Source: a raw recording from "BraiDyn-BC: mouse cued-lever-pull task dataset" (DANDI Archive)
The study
The dataset pairs wide-field cortical calcium imaging with behavioural measurements while 25 water-restricted, head-fixed mice learn over 15 sessions to pull a lever after a tone for water. Mice were also imaged at rest and, under anaesthesia, during sensory stimulation.

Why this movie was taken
It is one of the resting-state recordings, made after training day 1 with the mouse sated: no tones or rewards, lever free to pull. Male VGluT1-Cre::Ai162 mouse, 102 days old; GCaMP6s in excitatory neurons reports population activity, not single cells, through intact skull. Olfactory bulbs at top, visual cortex at bottom, left hemisphere on the left. Left panel: blue-excited fluorescence, fixed contrast. Right: blue minus violet dF/F (reduces blood-flow signals; some remain on vessels), relative to each pixel's 25th percentile in this clip, -5.8% (black) to +22.1% (white). An excerpt of 59.4 s, 199 frames, 0.3 s each (9 raw frames averaged); scale not recorded. Lever pulls: 5.1, 19.9-20.0, 21.3-23.1, 23.7-29.1, 29.5-29.6, 30.9, 38.0, 38.7, 39.8-47.0, 47.4, 47.9 s. Lick contacts: 8.8-9.2, 13.7, 18.4-18.7 and several from 53.0 to 58.8 s. Load-sensor body movement was highest at about 20-30 and 40-52 s.

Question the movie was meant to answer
How does activity across the dorsal cortex vary during uncued rest, and does it relate to spontaneous movement, lever pulls or licking?

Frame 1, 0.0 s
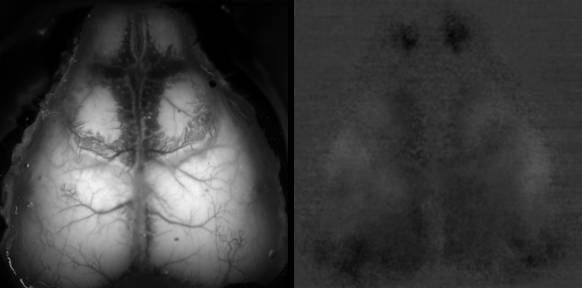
The excitatory neurons of the dorsal cortex are near their low baseline, with no lever pull or lick yet recorded. Through the intact skull we see both hemispheres, from the olfactory bulbs through frontal motor areas and somatosensory cortex to visual cortex, with surface vessels and the midline sinus absorbing light over the tissue. In these VGluT1 neurons, spiking and synaptic input let calcium in, and GCaMP6s brightens when it binds that calcium. Each pixel therefore sums many cell bodies, dendrites and axons, and the slow indicator stretches brief bursts over a second or so.

In the dF/F map most cortex lies close to its own 25th percentile. The lateral cortex of both hemispheres, probably somatosensory, is modestly higher, while spots in the two olfactory bulbs and the posterolateral margins, near visual cortex, are lower. The rough left-right symmetry fits callosal coupling and shared thalamic and neuromodulatory input, known from other work, although residual blood-flow signal could contribute to the darkest patches.

In other studies, spontaneous movement and arousal drive activity across much of dorsal cortex. With the mouse sated and uncued, this recording asks whether self-initiated pulls, licks and body movements do so here, or whether activity also fluctuates without them.

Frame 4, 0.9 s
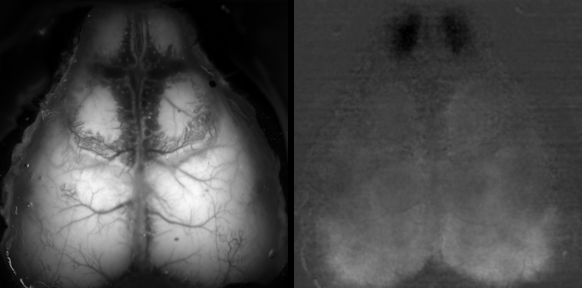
The excitatory neurons of posterior cortex become active together in both hemispheres. The earlier lateral, probably somatosensory, elevation fades by 0.6 s. Within the next 0.3 s, dF/F rises across visual cortex and the neighbouring medial, probably retrosplenial, cortex, and more weakly toward frontal areas. GCaMP6s can report a burst this fast, whereas blood-volume changes usually take a second or more, so calcium entry is the likelier cause.

Because no pull or lick has been recorded, neither is needed for this event. The near-synchronous bilateral onset points to shared drive, perhaps thalamic or arousal-related input, with callosal axons helping to align the hemispheres. Unmeasured whisking, eye movement or a visual stimulus could also have triggered it.

The olfactory bulbs behave differently: both dip further by 0.3-0.6 s and are only slightly recovered as the cortex brightens. Reduced sniff-driven input to mitral and tufted cells could explain this, but so could residual blood signal.

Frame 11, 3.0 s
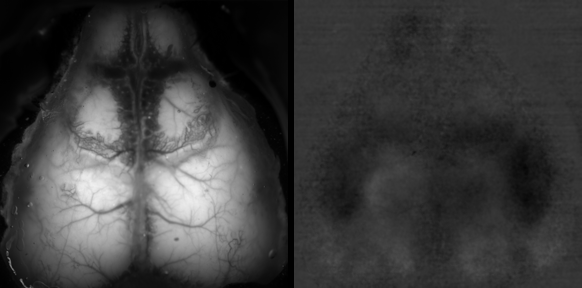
The excitatory neurons of visual cortex complete a strong bilateral burst, peaking around 1.2-1.5 s and fading through 2.4 s to near baseline by 3.0 s. The steep rise followed by a decay of about a second suggests brief firing, with the tail stretched by slow calcium unbinding from GCaMP6s.

The weak frontal rise does not last: by 1.2-1.8 s lateral frontal cortex dims while visual cortex is at its brightest. This weakens a uniform arousal surge as the explanation and favours visual or visually linked thalamic drive, though no stimulus or eye movement was measured. There is still no pull or lick.

Lateral, probably somatosensory, cortex then falls below its baseline on both sides, deepest at 3.0 s. Lower synaptic drive during quiet posture or reduced whisking could explain it, but a delayed, uncorrected blood-volume change is also possible. The olfactory bulbs recover, dip again at 2.4-2.7 s and partly recover, out of step with the cortex, so their input probably fluctuates separately.

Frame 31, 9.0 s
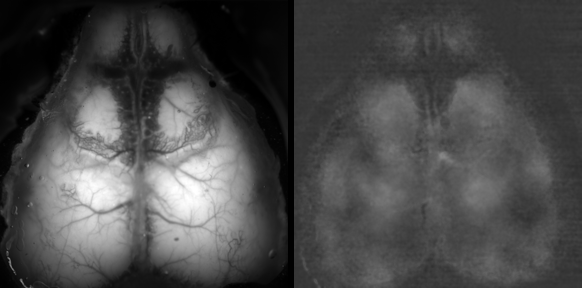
The mouse's cortex switches from posterior quiet with frontal activity to broad activation. After the visual burst and a brief widespread lift at 4.2 s, visual cortex falls below baseline by 4.8 s and joins the already low somatosensory areas. Reduced synaptic drive is likely, though uncorrected blood volume could deepen these lasting dips.

A short lever pull registers at 5.1 s without a widespread surge. By 6.0-6.6 s, excitatory neurons light up in bilateral anterolateral frontal cortex, probably secondary motor cortex, together with a medial frontal-retrosplenial strip. The strip switches off by 7.2 s and returns by 8.1 s, whereas the anterolateral foci peak near 8% at 6.9-7.5 s and stay high. Faint frontal foci at 3.9-4.2 s had faded by 5.1 s, so the pull's role is uncertain.

From 8.7 s, during lick contact and a roughly fourfold rise in load-sensor movement, somatosensory and visual areas recover while the frontal foci hold at 5-6%. Movement feedback plus arousal could explain this, but a midline vein brightens at the first step, so brain movement or blood may inflate it. Anterolateral motor cortex supports lick preparation in other studies, but one lick cannot establish that here. The bulbs brighten at 6.0 s, darken at 8.1 s and recover, still following their own rhythm.

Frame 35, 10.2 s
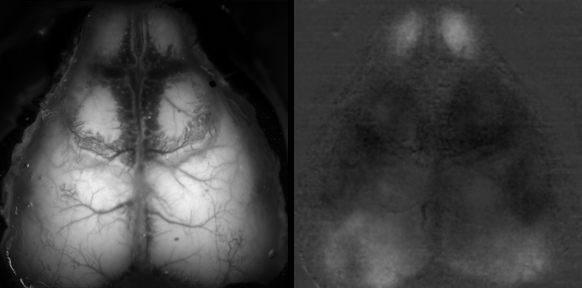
The cortex shifts from broad activation to a posterior pattern within about a second. As lick contact ends at 9.2 s, excitatory neurons in paired medial foci, probably hindlimb or trunk somatosensory cortex, stay active until 9.6 s. Visual cortex then rises on both sides and peaks at 9.9 s, more strongly on the left (about 12% against 7%), while frontal and lateral somatosensory areas fall, ending 1-3% below baseline at 10.2 s.

A return to quiet after the lick could remove movement feedback and motor drive, while separate visual or thalamic input excites posterior cortex. This repeats the visual-frontal opposition of the first burst, again without a pull. However, the fall is steep for slow GCaMP6s unbinding alone, so incompletely corrected blood volume may deepen it.

Both olfactory bulbs brighten from 9.3 s, peak around 9.6-9.9 s and then begin to fade. Stronger sniffing that drives mitral and tufted cells is plausible, but breathing was not reported. Unlike in the first visual burst, the bulbs now peak close to visual cortex, so their timing relative to it is not fixed.

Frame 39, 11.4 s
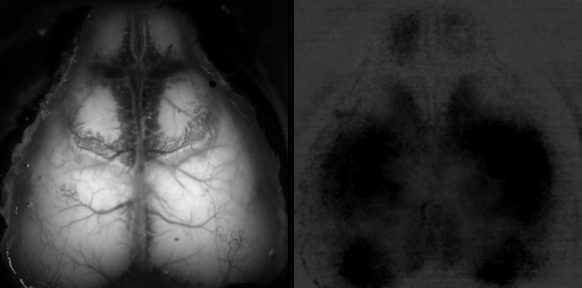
The mouse's sensory cortex drops into a deep bilateral trough about two seconds after the lick, with no new pull or lick and little load-sensor movement. Visual cortex loses most of its burst by 10.5 s, and its lateral parts fall below baseline from 10.8 s. The low in the frontal and somatosensory areas deepens in anterior somatosensory cortex first, then spreads backward until much of lateral somatosensory cortex is at the bottom of the scale. Retrosplenial and neighbouring midline cortex stays closer to baseline, so this is not a uniform shutdown.

Excitatory neurons there probably lose thalamic and recurrent drive as the mouse goes quiet: uncorrected fluorescence falls too, by about 4% below baseline in lateral cortex. Vessels appear to absorb less light as the trough forms, not more, so the blood correction adds to its depth, most clearly in medial somatosensory cortex, and the depth is not a direct measure of silence.

Anterolateral frontal cortex partly recovers by 11.4 s, while a more medial strip stays low. The bulbs outlast the visual burst, the left fading before the right, and both dip below baseline by 11.4 s, which again suggests separate input.

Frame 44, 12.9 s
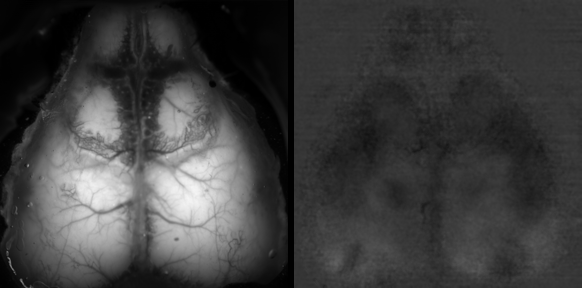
The excitatory neurons of the dorsal cortex climb out of the trough without a pull or lick, region by region. Anterolateral frontal cortex, probably secondary motor, leads: it rises slightly above baseline on both sides at 11.7 s while most somatosensory cortex is still deep, then fades by 12.6 s. The next lick comes only at 13.7 s, so this brief rise cannot be tied to it.

Lateral somatosensory cortex partly recovers on the left by 12.0 s, but on the right only by 12.3 s, whereas the medial, probably hindlimb and trunk, areas recover on both sides together at 12.3 s. Callosal coupling therefore does not lock the lateral areas together here, perhaps because whisker or facial input differs between sides. The rapid lift suggests returning thalamic and recurrent drive, though clearing blood signal may add to it. Posterior cortex, including visual areas, rises modestly above baseline by 12.6-12.9 s, while anterolateral somatosensory cortex stays low.

Both olfactory bulbs instead deepen from 11.7 s and recover only at 12.9 s, consistent with separate, perhaps breathing-related, input.

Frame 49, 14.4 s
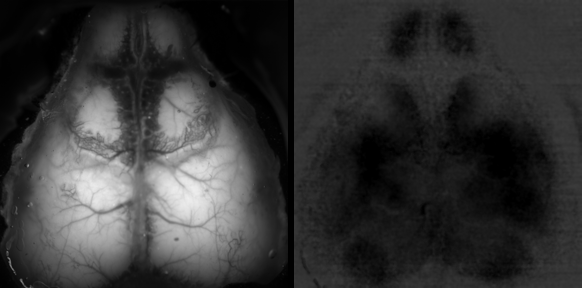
The dorsal cortex falls back into a bilateral trough that begins before the lick at 13.7 s and deepens through it. By 13.2 s the modest posterior activity is collapsing and left anterior somatosensory cortex drops first. Paired foci in visual cortex are low around 13.5-13.8 s, lift briefly at 14.1 s as somatosensory cortex sinks further, and sink again by 14.4 s. The right side catches up by 14.1 s and is the lower one laterally at 14.4 s.

This lick brings no broad activation like that around the 9.0 s lick, so lick contact alone does not set cortical state here. The load sensor offers a reason: movement rose about fourfold around the earlier lick but stays low around this one, so body movement or linked arousal probably made the difference. Anterolateral frontal cortex does return near baseline from 13.5 s, while a medial strip stays low. Local motor drive may offset the decline, but one brief lick cannot show that.

Excitatory neurons probably lose thalamic and recurrent input again, with residual blood-volume signal possibly deepening the low. Both bulbs dip from 13.5 s, this time alongside somatosensory cortex, so their separation from it is not constant.

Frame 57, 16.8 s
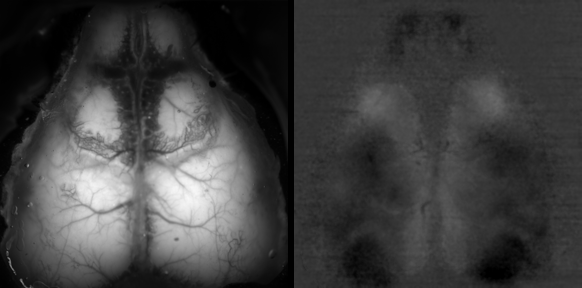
The mouse's cortex leaves the trough through frontal and midline areas, in two pulses with no pull or lick and with load-sensor movement low. At 14.7 s excitatory neurons in bilateral anterolateral frontal cortex, probably secondary motor, become active together with paired foci beside the midline, probably posteromedial motor cortex, and more weakly with retrosplenial cortex and small spots lateral to visual cortex. The midline part has faded by 15.3 s, while the anterolateral foci stay active to 15.6 s. They fade sharply by 15.9 s, when most posterior cortex is low again, then return by 16.2 s. By 16.8 s medial frontal and retrosplenial cortex join them as a continuous bilateral strip.

This resembles the frontal-retrosplenial pattern after the 5.1 s pull, so a recorded pull is not needed to evoke it. Reciprocal frontal-retrosplenial connections, known from other work, could link these areas; unmeasured facial movement could also engage them. Visual foci stay deeply low, the right lower at 16.8 s, again opposing frontal activity. Lateral somatosensory cortex returns near baseline on the left but only partly on the right, and residual blood signal may deepen the lows. The bulbs recover by 15.6 s, then dip mildly.

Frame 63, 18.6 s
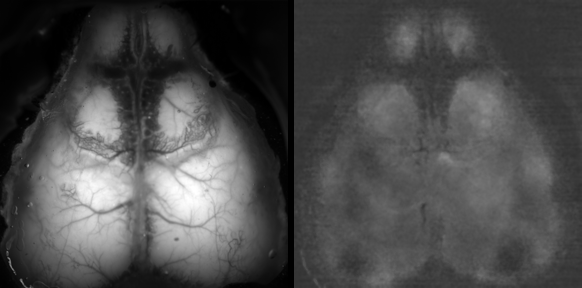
The mouse's cortex moves from sustained frontal activity to broad activation around the lick at 18.4-18.7 s. Before it, anterolateral frontal neurons stay active while visual cortex remains low. Midline activity fades by 17.4 s; at 17.7 s the frontal activity extends back along both lateral margins, probably orofacial sensorimotor cortex, then retracts as retrosplenial cortex returns at 18.0 s. Lick preparation could explain the frontal activity, but its earlier pulses without a lick leave this uncertain.

Between 18.0 and 18.3 s most cortex rises together, and by 18.6 s bilateral lateral, probably somatosensory, foci join in. Load-sensor movement rises several-fold in this period, as around the 9.0 s lick and unlike around the 13.7 s lick, so movement feedback plus arousal is plausible. However, the midline sinus and a right-sided vein brighten sharply at 18.3 s, so brain movement or blood signal probably inflates that step. The spread persists as the vessels fade, which favours a neuronal contribution.

The bulbs flip from slightly low at 18.0 s to bright by 18.6 s, perhaps through renewed sniffing.

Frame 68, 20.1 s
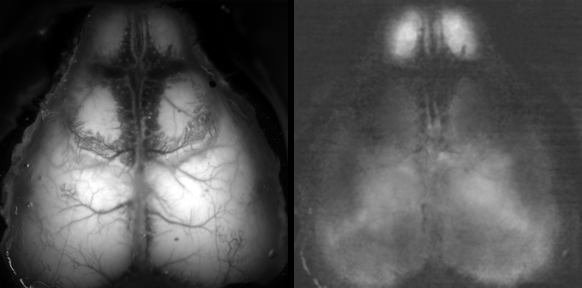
The mouse's cortex shifts from frontal to posterior activity before the next lever pull. As the lick ends, anterolateral frontal excitatory neurons lose activity, reaching near baseline by 20.1 s, while lateral, probably orofacial, foci persist to about 19.5 s. Medial frontal cortex behaves differently: it surges to 7-8% at 19.2-19.5 s before fading. From 19.2 s, a bilateral band strengthens from medial, probably hindlimb and trunk, somatosensory cortex through parietal cortex along the front of visual cortex, strongest on the right. Visual cortex climbs out of its low, though less than the band.

The medial frontal surge and the band both rise about 0.7 s before the 19.9 s pull, so the pull cannot have started them. Motor drive for the coming movement could account for the frontal part, and postural or limb feedback for the band, as load-sensor movement is already above its earlier level; arousal could add to both. Brief sinus and vein changes at 18.9-19.2 s probably reflect brain movement or blood, unlike the steadily growing band.

Both bulbs brighten to their highest level so far at 19.8 s and stay bright, perhaps through vigorous sniffing onto mitral and tufted cells.

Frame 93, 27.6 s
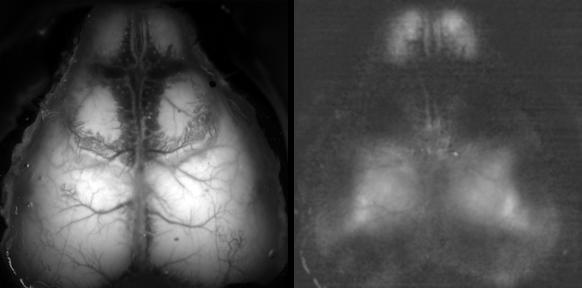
The mouse's cortex settles into a sustained body-movement state during the long lever pulls (21.3-23.1 s and from 23.7 s). Excitatory neurons in the bilateral medial, probably hindlimb, trunk and perhaps forelimb, somatosensory cortex step up within about 0.3 s of pull onset, most on the right, and stay active throughout. Ongoing postural and limb feedback through thalamus is the likely drive, since body movement is high and the activity far outlasts GCaMP6s decay after a single burst. In its task this mouse pulls with the right forelimb, whose feedback would favour the left hemisphere, so the step probably reflects whole-body movement more than the pulling limb.

Visual cortex steps up together with it and peaks at 22.5 s, most strongly towards the right posterolateral margin, then fades to near baseline by 27.6 s though the lever is still displaced. Arousal could explain this: in other mice it excites visual cortex only transiently (PMC5883328). Vessels stand out at 22.5 s, so blood signal may contribute. As visual cortex fades, small paired foci sharpen at the lateral edge of the active region, perhaps trunk or posterior whisker cortex.

Anterolateral frontal cortex stays at baseline, while medial frontal cortex rises with the visual surge. The bulbs peak near 22.5 s, weaken by 26.4 s and partly recover, perhaps tracking sniffing.

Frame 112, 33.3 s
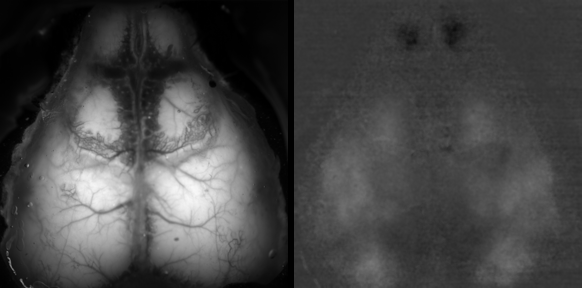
The mouse's cortex leaves its movement state as the long pull ends at 29.1 s. Excitatory neurons in medial, probably hindlimb and trunk, somatosensory cortex stay active to 30.0 s, with a small extra rise on the left at 29.7 s, just after the brief 29.5 s pull. They then fade steeply by 30.6 s as load-sensor movement drops, leaving an oblique parietal band along the front of visual cortex that is weak by 32.4 s. This timing supports limb and postural feedback as the sustaining drive, with GCaMP6s decay stretching its end. Bright midline vessel streaks fade too, probably as brain movement subsides.

The brief 30.9 s pull brings no comparable surge, only a 1-2% rise on the left. Both small left-sided responses would fit feedback from the right forelimb this mouse uses in its task, though the limb was not recorded. By 32.4-33.3 s, modest activity emerges in bilateral lateral, probably whisker or orofacial, somatosensory cortex, frontal motor foci and paired visual foci. Whisking or a return to spontaneous thalamocortical activity could explain this. Frontal and visual areas now rise together, so their earlier opposition is not fixed.

The bulbs outlast the movement, brighten again at 31.2-31.5 s, then collapse below baseline by 33.3 s, perhaps as vigorous sniffing stops.

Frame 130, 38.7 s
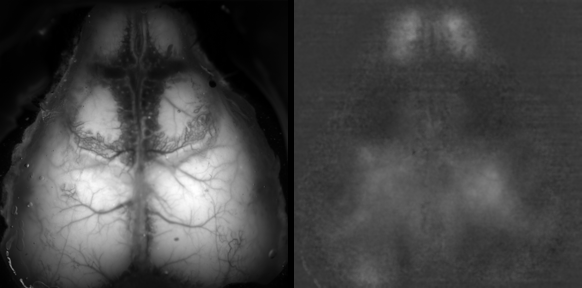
The excitatory neurons of the mouse's medial, probably hindlimb and trunk, somatosensory cortex become active twice, only the second time near lever pulls. By 33.9-34.2 s both sides brighten, with retrosplenial and medial visual cortex, although no pull or lick is recorded, while the lateral visual foci hold their earlier level. Retrosplenial and visual activity is lost by 35.1 s, but the medial foci fade more slowly, last on the right, and are nearly gone by 36.9 s. Load-sensor movement stays low throughout, so spontaneous thalamocortical drive is at least as likely as a small postural adjustment.

Retrosplenial strips switch on at 36.3 s together with left visual cortex and fade by 37.5 s, and modest lateral, probably whisker or orofacial, activity persists to 37.8 s. By 38.7 s the medial pattern returns, again stronger on the right, after the 38.0 s pull and during the next. Movement feedback fits, as body movement now rises, but the first episode shows that a pull is not required. Anterolateral frontal cortex stays low both times.

Both bulbs brighten with each medial episode and darken between them at 36.0 s, so sniffing and medial cortical activity may rise together here, perhaps through shared arousal.

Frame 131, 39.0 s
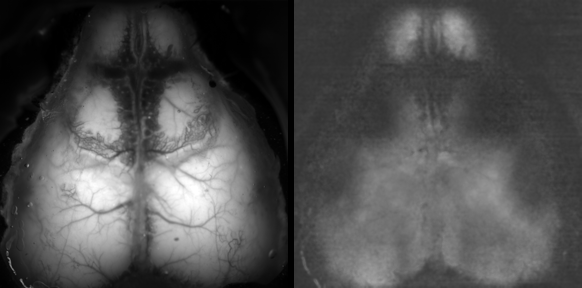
The excitatory neurons across posterior cortex join the medial somatosensory activity within 0.3 s, after the brief 38.7 s pull and about 0.8 s before the long pull at 39.8 s. Visual cortex rises most, by 5-7% on both sides, along with retrosplenial cortex, the posterolateral margins and a medial frontal strip. The medial somatosensory foci rise by only about 3%, equally on the two sides, so their right bias persists. Central and medial visual cortex stays dimmer than the posterior and lateral parts.

Such fast bilateral recruitment suggests shared thalamic or neuromodulatory drive. Arousal at movement onset is plausible, as load-sensor movement is rising, and the posterior spread recalls the surge at 22.5 s. Feedback from the brief pull could contribute, but limb input alone would not readily explain visual recruitment. Midline vessels also stand out, so brain movement or blood signal may inflate the step there.

Anterolateral frontal and lateral somatosensory cortex stay low, so the activation is not global. Both bulbs brighten further, again alongside the medial activity, perhaps through stronger sniffing.

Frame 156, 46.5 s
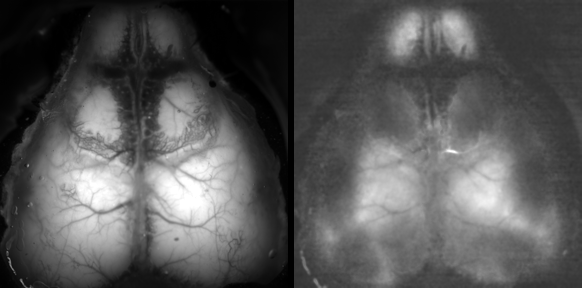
The mouse's cortex re-enters the sustained body-movement state during the long pull from 39.8 s. Visual cortex and the posterolateral margins are already high by 39.3 s, before this pull, stay at 10-13% to about 40.8 s, strongest on the right, and fall to about half by 42.6 s. At pull onset it is medial, probably hindlimb and trunk, somatosensory cortex that steps up, twice as much on the left (5% against 2.6%) within 0.3 s, and both sides then stay active. A left bias would fit feedback from the right forelimb this mouse uses in its task, although the earlier long pull began with a right bias. The order strengthens the split between transient arousal or visual drive around movement onset and ongoing limb and postural feedback.

The left side reaches its own peak near 44.4 s. By 46.5 s, just before the lever is released, medial somatosensory activity climbs again, most on the right, and paired posterolateral foci and narrow visual strips sharpen. Renewed movement could add feedback. Anterolateral frontal cortex lifts only modestly from its low. A midline vessel branch brightens from about 42.3 s and surface veins stand out more darkly at 46.5 s, so brain movement or blood may inflate this late step.

Both bulbs stay bright, easing at 42.6 s and strengthening by 46.5 s, consistent with continued sniffing.

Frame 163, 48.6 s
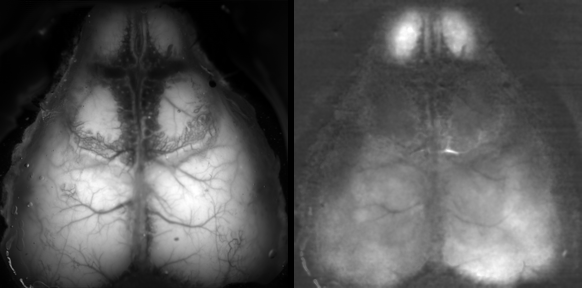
The cortex shifts from medial somatosensory activity to a strongly right-sided posterior burst about a second after the long pull ends. Excitatory neurons in medial, probably hindlimb and trunk, somatosensory cortex stay near 14-16% to 48.0 s, through the lever release at 47.0 s and the brief pulls at 47.4 and 47.9 s, and then drop to about 10% by 48.6 s. Load-sensor movement remains near its highest level, so this drop is not simply the end of body movement; a change in the kind of movement, or of cortical state, is more likely.

At 47.4 s frontal cortex lifts slightly and right lateral, probably whisker, somatosensory cortex rises. By 48.3 s right visual cortex surges along with a focus at its anterolateral edge, and by 48.6 s it is at about 19% against 12% on the left. Arousal alone would not readily explain this asymmetry; left-sided visual or whisker input, perhaps from self-movement, is plausible but unmeasured. Because this surge comes late in the movement period, visual surges are not tied only to long-pull onset.

Anterolateral frontal cortex sinks back toward its low by 48.6 s. Both bulbs brighten further, the left more, perhaps through stronger sniffing.

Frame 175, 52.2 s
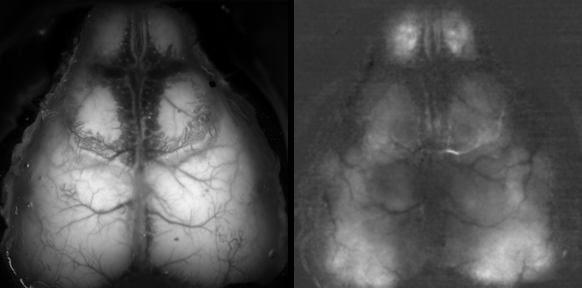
The excitatory neurons of visual cortex enter a second, longer burst, now on both sides, with no lever pull or lick recorded but with body movement still high. The first right-sided surge subsides by 49.2 s, leaving a focus at the anterolateral edge of right visual cortex. By 49.8 s both visual cortices reach about 20%, and the right holds the top of the scale at 50.4-51.0 s. Activity still high at 52.2 s outlasts GCaMP6s decay from one brief event, so visual or visually linked thalamic drive probably continues.

The burst begins as a broad event: between 49.2 and 49.8 s medial somatosensory cortex rises again from 6-7% to 11-13%, and retrosplenial, medial frontal and right lateral somatosensory cortex rise too, which arousal or renewed movement could explain. Medial somatosensory and retrosplenial cortex then decline, lowest at 52.2 s, as body movement wanes, while frontal and left lateral somatosensory cortex lift modestly. Veins darken as the burst proceeds, so blood may deepen the medial low.

The left bulb collapses by 49.8 s while the right stays bright; the right then dims by 51.6 s before both recover. Shared sniffing or arousal alone cannot explain this. Olfactory nerve input is ipsilateral, so unequal nostril airflow, perhaps from face contact, is plausible.

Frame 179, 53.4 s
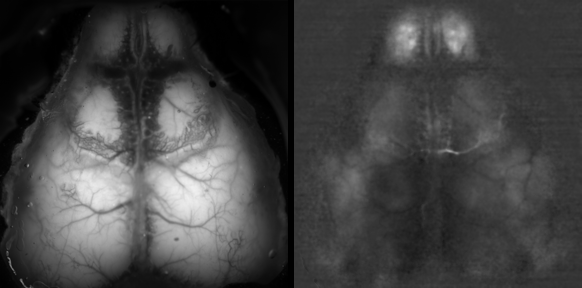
The excitatory neurons of visual cortex end their long bilateral burst as licking begins. Already waning, the burst is still 11-13% at 52.5 s, falls to 7-8% by 52.8 s, before the first recorded lick contact at 53.0 s, and is near baseline by 53.4 s. This final collapse over about a second is compatible with visual or thalamic drive stopping and calcium unbinding from GCaMP6s. Because the decline starts well before it, lick contact cannot have triggered it; falling body movement or an unmeasured change in facial movement or state could have.

Retrosplenial and medial somatosensory cortex sink further, perhaps partly through blood signal, while lateral, probably whisker or orofacial, somatosensory cortex holds modest activity, clearest on the left. Orofacial feedback could help maintain it. The small frontal lift fades rather than growing, so these licks, like the 13.7 s lick, bring no immediate broad activation.

Both bulbs stay bright through the cortical decline, consistent with continued sniff-driven input that is separate from visual drive.

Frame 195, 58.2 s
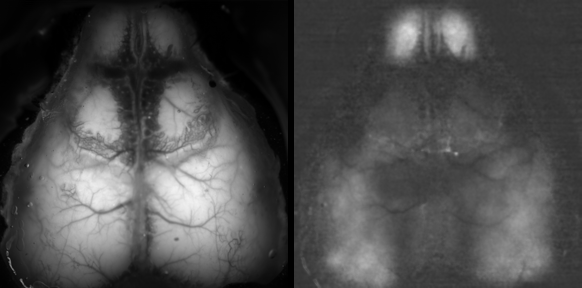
The excitatory neurons of visual cortex burst repeatedly during the licking period, while medial, probably hindlimb and trunk, somatosensory cortex stays low. Both sides are bright by 54.3 s, the left more. By 54.9 s the right has dimmed sharply, recovers by 55.5 s and dims again, while the left persists near 11% to 55.8 s; both have largely faded by 56.7 s. This left bias reverses that of the 48.3 s surge, so hemispheric dominance is not fixed; uneven visual input from eye or face movements could explain both, though neither was measured.

From 57.3 s, visual activity regrows together with lateral, probably whisker or orofacial, somatosensory cortex, and both are strong on both sides by 58.2 s. Orofacial feedback plus arousal is plausible. Retrosplenial cortex recovers from its low, while the lateral frontal margins dip at 56.7-57.3 s, so licking brings no sustained frontal surge here. The medial areas stay quiet although load-sensor movement is about twice the session average, apart from a 3-4% rise on the right near 57.3 s. Movement of a different kind, without strong limb or trunk feedback, could explain this, and blood signal may deepen the low.

Both bulbs stay bright and strengthen by 58.2 s, perhaps through sustained sniffing.

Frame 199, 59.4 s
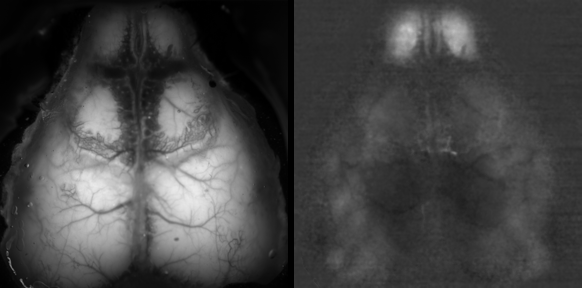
The mouse's posterior and lateral cortex loses its broad activation as the last recorded lick ends at 58.8 s. Excitatory neurons in visual and lateral, probably whisker or orofacial, somatosensory cortex are strongest around 58.5 s and still high in visual cortex at 58.8 s. They then fade on both sides to weak remnants by 59.4 s. Loss of orofacial feedback and arousal fits this timing, but visual cortex also collapsed as licking began at 53 s, so licking alone does not govern it.

Retrosplenial cortex gives up its recovery, and medial, probably hindlimb and trunk, somatosensory cortex sinks just below baseline, perhaps deepened by dilated vessels. The lateral frontal margins instead rise slightly at 59.4 s, another hint of frontal-posterior opposition. Both bulbs dim by about a fifth to a quarter but remain bright, consistent with continuing sniff-driven input.

Across this clip, medial somatosensory and neighbouring parietal activity follows body movement best (correlation about 0.9 over 2 s averages), although it also falls at 48.3 s while movement is high. Anterolateral frontal activity does not follow movement, and early visual and frontal bursts occur without a recorded pull, lick or movement increase.

